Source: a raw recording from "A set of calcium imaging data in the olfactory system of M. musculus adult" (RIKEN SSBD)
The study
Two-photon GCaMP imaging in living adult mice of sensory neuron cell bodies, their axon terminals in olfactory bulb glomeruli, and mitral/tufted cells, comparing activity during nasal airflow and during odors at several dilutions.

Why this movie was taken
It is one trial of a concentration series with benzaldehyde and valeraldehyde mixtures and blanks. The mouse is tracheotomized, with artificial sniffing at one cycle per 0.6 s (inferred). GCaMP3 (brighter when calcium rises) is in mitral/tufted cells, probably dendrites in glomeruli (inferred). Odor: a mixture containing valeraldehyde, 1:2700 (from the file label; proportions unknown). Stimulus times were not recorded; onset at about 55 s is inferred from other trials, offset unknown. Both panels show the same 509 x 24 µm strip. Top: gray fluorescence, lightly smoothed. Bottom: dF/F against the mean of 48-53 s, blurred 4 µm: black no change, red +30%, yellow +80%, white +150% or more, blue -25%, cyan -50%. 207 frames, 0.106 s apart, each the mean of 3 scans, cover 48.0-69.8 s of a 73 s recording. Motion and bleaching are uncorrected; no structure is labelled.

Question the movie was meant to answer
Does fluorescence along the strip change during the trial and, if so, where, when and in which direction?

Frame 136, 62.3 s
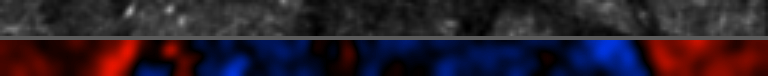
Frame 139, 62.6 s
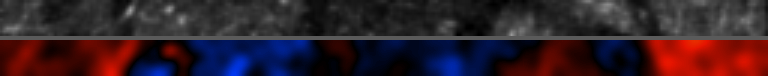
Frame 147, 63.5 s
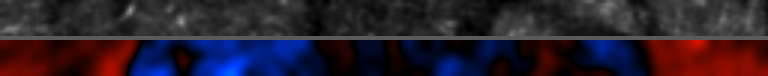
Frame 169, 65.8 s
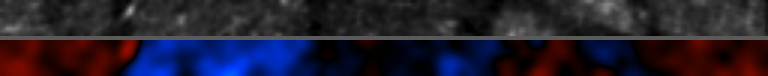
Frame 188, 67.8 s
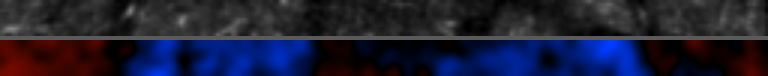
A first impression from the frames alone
The strongest responder undershoots slowly and stops following airflow for over 7 s. Seen: the patch is about -2% at 62.3 s, -6% at 62.6 s, -11% at 63.5 s and about -15% at 65.8 s, then stays low to the end. Its airflow swing is about 1% instead of 5%, while the pair still follows every sniff. The low region has nearly the borders of the earlier response, which a field-wide drift would not predict. Blank patches drifted about -7% but kept their rhythm (notes). Inference: adapted sensory terminals, presynaptic inhibition, or an activity-dependent hyperpolarization of the tufts. Two further options: a lower resting calcium could put GCaMP3 in the flat foot of its cooperative curve, hiding a surviving rhythm, or brightly fluorescing tufts could have bleached more than the rest.

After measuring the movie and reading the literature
After odor, one patch dims and barely pulses
In all four odor recordings opened from one mouse, a patch in the smell centre that an odor had excited dropped below its resting brightness afterwards and pulsed only weakly with each artificial sniff until the clip ended about 7 seconds later, but not in the one recording without odor.

Patches in the olfactory bulb, probably glomeruli, pulse with imposed airflow even without odor. In this trial one large patch is driven hard by a valeraldehyde mixture and then does not return to rest. It sinks to -8% by 62.8 s and -15% by 65.8 s, with nearly the borders of its earlier response. Its sniff rhythm, 4.7% before odor, is at noise level at 62.3-63.6 s and recovers to about a quarter by the end, but about 100° away from its old timing. Other regions keep pulsing, so air still flows. The undershoot is confirmed; "stops following airflow" must be narrowed to a strong reduction with changed timing.

The same patch shows undershoot with reduced rhythm in four of four odor trials and not in the one blank. In three of four the rhythm falls to about a third or less; at valeraldehyde 1:900 it keeps 36-53%. All come from one mouse and one strip, and the blank began in a different state.

That strong responders do this is not supported. At benzaldehyde 1:300 the left region rises 81%, close to the large patch's 84%, yet stays raised and keeps pulsing. At benzaldehyde 1:900 the large patch responds half as much as here but sinks almost twice as far.

Could processing have made it? The colour scale and undeducted offset change percentages, not signs; three-scan averaging applies equally before and after; averaging over the patch does not hide scattered rhythms, since per-pixel amplitude also falls from 4.87 to 1.25. The clip begins at 48 s and ends at 69.8 s, so recovery is unseen. Bleaching is unlikely because the patch is bright again in other trials. The indicator's floor is not reached, though partial compression remains possible: lower levels do go with smaller rhythms. Lateral motion is small; depth motion was not measurable.

The cause is untested. Withdrawn airflow-linked input, from adapted sensory neurons or reduced release, is the simplest account (about 0.5); inhibition or hyperpolarization of the tufts is a serious rival (about 0.35). Two measurements sit badly with simple loss of input: level and rhythm follow different time courses, and the returning rhythm is re-timed in three of four trials.

The nearest paper I opened shows minutes-long loss of glomerular odor responses after prolonged odor, attributed to the periphery; another shows airflow supports resting glomerular calcium. What is left as new is the after-effect on the airflow rhythm. The source paper was not reachable and may plot it. Imaging sensory terminals or glutamate in the same patch until recovery would decide.

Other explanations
1. Bulbar inhibition or after-hyperpolarization of the tufts. FOR: slow deepening; odor-dependent depth; changed timing of the remaining rhythm. LP dips to about -15% just after onset in both Bz trials, weak evidence since blank LP reaches -11% and right -14.5% in that window. AGAINST: left region shows nothing of the kind; no direct test. About 0.35; may coexist.
2. GCaMP3's flat foot hides rhythm. FOR: lower columns have smaller rhythm (r 0.66-0.94 in odor trials); the pair, when at -29% in Bz300, also has only 0.17. AGAINST: from nearly equal starting brightness LP falls to 0.251 in Bz300, so at 0.302 there is room of 0.05, three times the baseline rhythm of 0.016; the main loss to 0.05 comes at only -8%, while the pair at -20% in Val900 keeps 0.39; in Bz900 rhythm grows from 0.29 to 1.23 at one level (-25%). Sole cause about 0.09; partial compression not excluded.
3. Bleaching. AGAINST: it scales rhythm with level; odor-trial baselines (0.33-0.43) all exceed the Bz300 end level (0.253), so brightness recovers. LP's 0.607 in the blank leaves slow bleaching across the session open. About 0.02.
4. Motion or focus. AGAINST: small lateral shifts, shared borders, neighbours brighter. Depth movement not measured. About 0.03.
5. Airflow stopped. AGAINST: other regions pulse. Under 0.01.

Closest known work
Nearest: PMC4585128 (opened in passages): a 30 s odor lowers later glomerular odor responses for minutes (70% at 1 min, recovered by 6 min), attributed to peripheral adaptation. Same: glomerular after-effect. Differs: tests odor responses, not resting level or airflow rhythm.
PMC8059884 (opened): glutamate and calcium at M/T glomeruli; suppression usually accompanied by less glutamate, OSN adaptation offered as one reason. Differs: passages read concern mainly the odor period.
PMC13116878 (opened): resting glomerular calcium partly depends on airflow-driven OSN firing; plugging the nostril lowers it. Differs: no odor after-effect in passages read.
PMC8474650 (opened): M/T output adapts more than receptor input; favours a bulbar rival. Differs: repeated odor responses.
PMC11908152 (opened): M/T suppression grows with excitation of others. Differs: concentration responses.
PMC7335155 (opened): receptor-level mixture antagonism in OSNs. Differs: not post-odor.
PMC6397952 (opened): M/T spike coding of concentration steps.
PMC6581506 (opened): slow presynaptic adaptation in Drosophila.
PMC5179112 (opened, no matching passage) and PMC8369031 (opened, only references matched).
Left as new: post-odor reduction and re-timing of airflow rhythm in one glomerulus-like patch, independent of response size; not found in print, one mouse.

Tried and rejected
- Response size predicts undershoot: correlation across columns is -0.62 in main but -0.17, -0.09 and +0.16 in Val900, Bz900 and Bz300; left is a counterexample.
- My first draft said the patch's own rhythm was wholly gone and the residue was neighbours' light. A check went against this: the residue fills LP and drops at its border. Its phase does match the left region in main and Val900, so overlapping processes of that timing remain possible, but in Bz900 it does not match.
- Rhythm loss only in excited tissue: rejected; the pair loses rhythm while suppressed during odor (Val900 0.10, Bz300 0.05 at 59 s).
- Injected rhythm is returned in full by the fit. The fit is linear, so this shows only that detrending does not erase it, not that the sensor would report it.
- Fitted amplitude at unrelated frequencies reaches 0.07 of baseline in main, so 0.05 is at noise; in Val900 it reaches 0.25.
- Blank as a perfect control: not accepted; LP starts brighter, the pair's rhythm is 1.5% against 9-10% in odor trials, and the mid region responds at about 55.8-61 s.

